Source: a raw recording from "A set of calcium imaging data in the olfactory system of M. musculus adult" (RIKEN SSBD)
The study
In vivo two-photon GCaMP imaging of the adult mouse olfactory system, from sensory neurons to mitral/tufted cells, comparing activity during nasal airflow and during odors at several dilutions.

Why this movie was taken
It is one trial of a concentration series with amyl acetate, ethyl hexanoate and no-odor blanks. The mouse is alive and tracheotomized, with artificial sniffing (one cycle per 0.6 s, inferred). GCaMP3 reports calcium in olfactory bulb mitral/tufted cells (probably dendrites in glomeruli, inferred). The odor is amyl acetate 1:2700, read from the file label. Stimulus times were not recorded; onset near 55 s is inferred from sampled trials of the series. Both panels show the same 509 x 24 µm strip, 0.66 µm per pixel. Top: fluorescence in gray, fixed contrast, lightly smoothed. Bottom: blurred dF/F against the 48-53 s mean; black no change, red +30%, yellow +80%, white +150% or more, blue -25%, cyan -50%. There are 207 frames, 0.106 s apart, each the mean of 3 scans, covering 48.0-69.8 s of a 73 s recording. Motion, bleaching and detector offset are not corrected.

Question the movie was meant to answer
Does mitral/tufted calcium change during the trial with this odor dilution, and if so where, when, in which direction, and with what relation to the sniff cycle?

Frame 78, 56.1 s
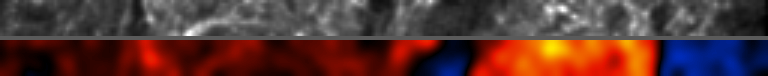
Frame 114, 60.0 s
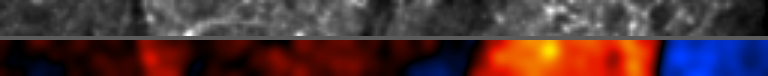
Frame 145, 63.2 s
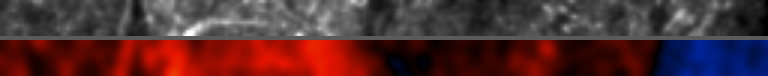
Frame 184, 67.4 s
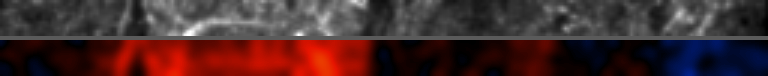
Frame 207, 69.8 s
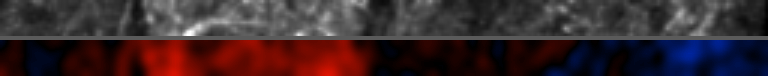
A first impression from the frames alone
A glomerulus hardly excited during odor becomes raised as the odor response ends, and stays raised. The frames show the patch near baseline at 61.7 s, clearly raised at 62.3 s, strongest around 63.6-64.2 s and still raised at 69.8 s. The rise builds over two or three sniffs, keeps pulsing with the sniff and stops at the gaps, so it looks like a stronger sniff-linked drive on a higher floor. It starts as the neighbour's response collapses and the far end is released. Inference: an off-response, loss of odor-recruited inhibition, odor leaving a receptor blocked or masked during the stimulus, or a network state change. About 8 s is long for simple post-inhibitory rebound. The thin process outside the gap also stands out more clearly afterwards, so a focus shift is a serious rival.

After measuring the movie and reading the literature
Glomerulus brightens after odor ends and stays bright
In one trial in one mouse, a cluster of nerve-cell endings in the olfactory bulb that was barely raised late in the odor brightened as the odor signal faded and stayed about a third brighter for the remaining eight seconds, still pulsing with each artificial sniff; the cause is untested.

First, what could not be tested: no same-dose repeat could be opened, odor timing is inferred, and there is no structural marker, clearance trace or measurement of inhibition or sensory input. The clear offset step is in 1 of 4 odor movies.

Within this trial the observation holds. The broad patch, probably one glomerulus, pulses with each artificial sniff in clean air. When acetate arrives it brightens modestly (+0.21 to +0.28), then falls back to about +0.07 while its right neighbour stays excited and the far end is suppressed. Near 61.5-61.7 s the neighbour's signal drops and the far end rebounds; the patch's next pulses, at 61.9 and 62.4 s, are taller. It peaks at +0.50, then holds at about +0.34 to the last frame. Sniff pulses grow from 0.14 to about 0.20 with no measurable phase shift, which is only in proportion to the higher mean.

A focus change is unlikely. The rise fades out at both gaps, lateral drift is below one pixel and partly reverses while the rise persists, and the other regions stay within about 11% of baseline. Depth itself was not measured. The thin outside band does rise, but with ethyl hexanoate it follows the left end, so it cannot be assigned to the patch.

Other movies limit the claim. The blank shows no step above 0.04 against 0.35 here. Amyl acetate 1:100 shows a weak version in a patch already raised. Ethyl hexanoate 1:900 shows suppression after odor, then a smaller overshoot; 1:100 shows a slow rise with almost no pulsing. Larger late pulses occur in 3 of 4 odor movies; ethyl hexanoate 1:100 shows the reverse.

My best account, at about 0.45, is a post-odor response from release or rebound of odor-recruited inhibition. This is inference: the patch mean was not suppressed late in odor. Falling residual odor at a sensitive receptor is nearly as good; the neighbour recovers first, which argues against it, but the phase does not discriminate. A chance state change remains, since the patch alone lost pulses near 51.5-52 s. Receptor unblocking explains return to baseline, not overshoot.

The kind of event is known. Post-odor activation of mitral/tufted glomeruli lasting seconds, with a pattern inverse to the odor response, is the subject of PMC13066794, which also suggests release from inhibition. PMC3578271 reports offset responses to isoamyl acetate and rebound firing. The source paper was not found and its figures could not be seen. What remains is one trial's sniff-by-sniff description, not a new phenomenon.

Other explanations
1) Residual odor falling through the excitatory range of a sensitive receptor. For: excited at odor onset and again as odor clears; the neighbour is still about +0.2 at 63-64 s and, in Aa 1:100, about +0.35 at the end. Against: here the neighbour is back to +0.05 by 67-69 s while the patch holds +0.34; 1:100 gives more late-odor excitation (+0.16 versus +0.08). Phase does not decide: the patch keeps its phase even during odor (0.09-0.13; Aa 1:100 0.21-0.24 against 0.23). About 0.30. 2) Spontaneous or network state change coinciding with offset. For: the clear step is in 1 of 4 odor movies; the patch alone loses pulses at about 51.5-52.0 s (to -0.30) while the far end keeps pulsing. Against: no step above 0.04 in the blank; timing next to the far end's release. About 0.14. 3) Odor blocks or masks the patch's receptor or airflow response, then unbinds. For: pulse amplitude 0.14, 0.11, 0.20. Against: explains return to baseline, not overshoot; mean not suppressed. About 0.07. 4) Focus or motion. For: depth was not measured, the thin band also rises, and proportional pulse growth is what a brightness change would give. Against: sub-pixel lateral drift, neighbours within about 11% of baseline, sharp borders, rise built over successive sniffs, pixel fit not a plain multiplication. About 0.03. 5) Bleaching, saturation, display scaling: wrong direction or measured absent. About 0.01.

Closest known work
Nearest: PMC13066794 (opened, passages): two-photon imaging of mitral/tufted dendrites in glomeruli, awake mice, 5 s odors. Glomeruli activated after offset are distinct from those activated during odor, ON and OFF patterns are anticorrelated and last several seconds; authors suggest release from odor-evoked inhibition. Same: cell type, compartment, after-offset activation, seconds-long persistence. Different: awake, other odors, GCaMP6f. Left as new: only the sniff-by-sniff description under artificial sniffing (phase kept, pulses larger in proportion), in one trial, and only in the sense that I did not see it in the passages read. PMC3578271 (opened): OFF responses to isoamyl acetate that follow stimulus duration; 2% of 91 responding glomerular regions OFF; rebound in 4 of 7 inhibited neurons; OFF cells described as transient. PMC6397952 (passages): mitral/tufted cells signalling concentration decrements, in spikes. PMC11908152 (passages): mitral/tufted glomeruli that respond less at higher dose, basis for the residual-odor rival; offset not addressed in passages read. PMC8059884 (passages): glutamate input can itself stay up after offset and suppression usually matches lower input, a caution against assuming lateral inhibition. PMC6597857 (passages): artificial inhalation; small transients after odor ascribed to incomplete clearance. PMC3761593 (odor afterimage; not in the open collection): known only through its citation.

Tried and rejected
Lateral drift, saturation and display scaling. Could display or averaging make it? dF/F against a fixed 48-53 s window cannot create a step in one region only, and the step is in the gray panel; but the unknown detector offset changes its size, the missed pulses at 51.5-52 s lower F0 slightly, 3-scan averaging blurs pulse phase, lossy 8-bit smoothed panels limit fine structure, and the excerpt ends at 69.8 s so recovery is unseen. The thin band as simply part of the patch: not supported; with ethyl hexanoate it follows the left end during odor (r 0.95-0.97) and here after offset it correlates equally with both (r 0.61, 0.60). Plain brightness scaling: slope 1.22-1.30 with positive intercept, limited by the offset. Late-odor and post-odor change patterns inside the patch match weakly (r 0.30). The small middle-region rise after odor (+0.09 to +0.11) is not claimed: the blank has +0.03 to +0.05 there. I withdrew the earlier argument that unshifted phase speaks against residual odor. Same-dose repeat: unavailable.

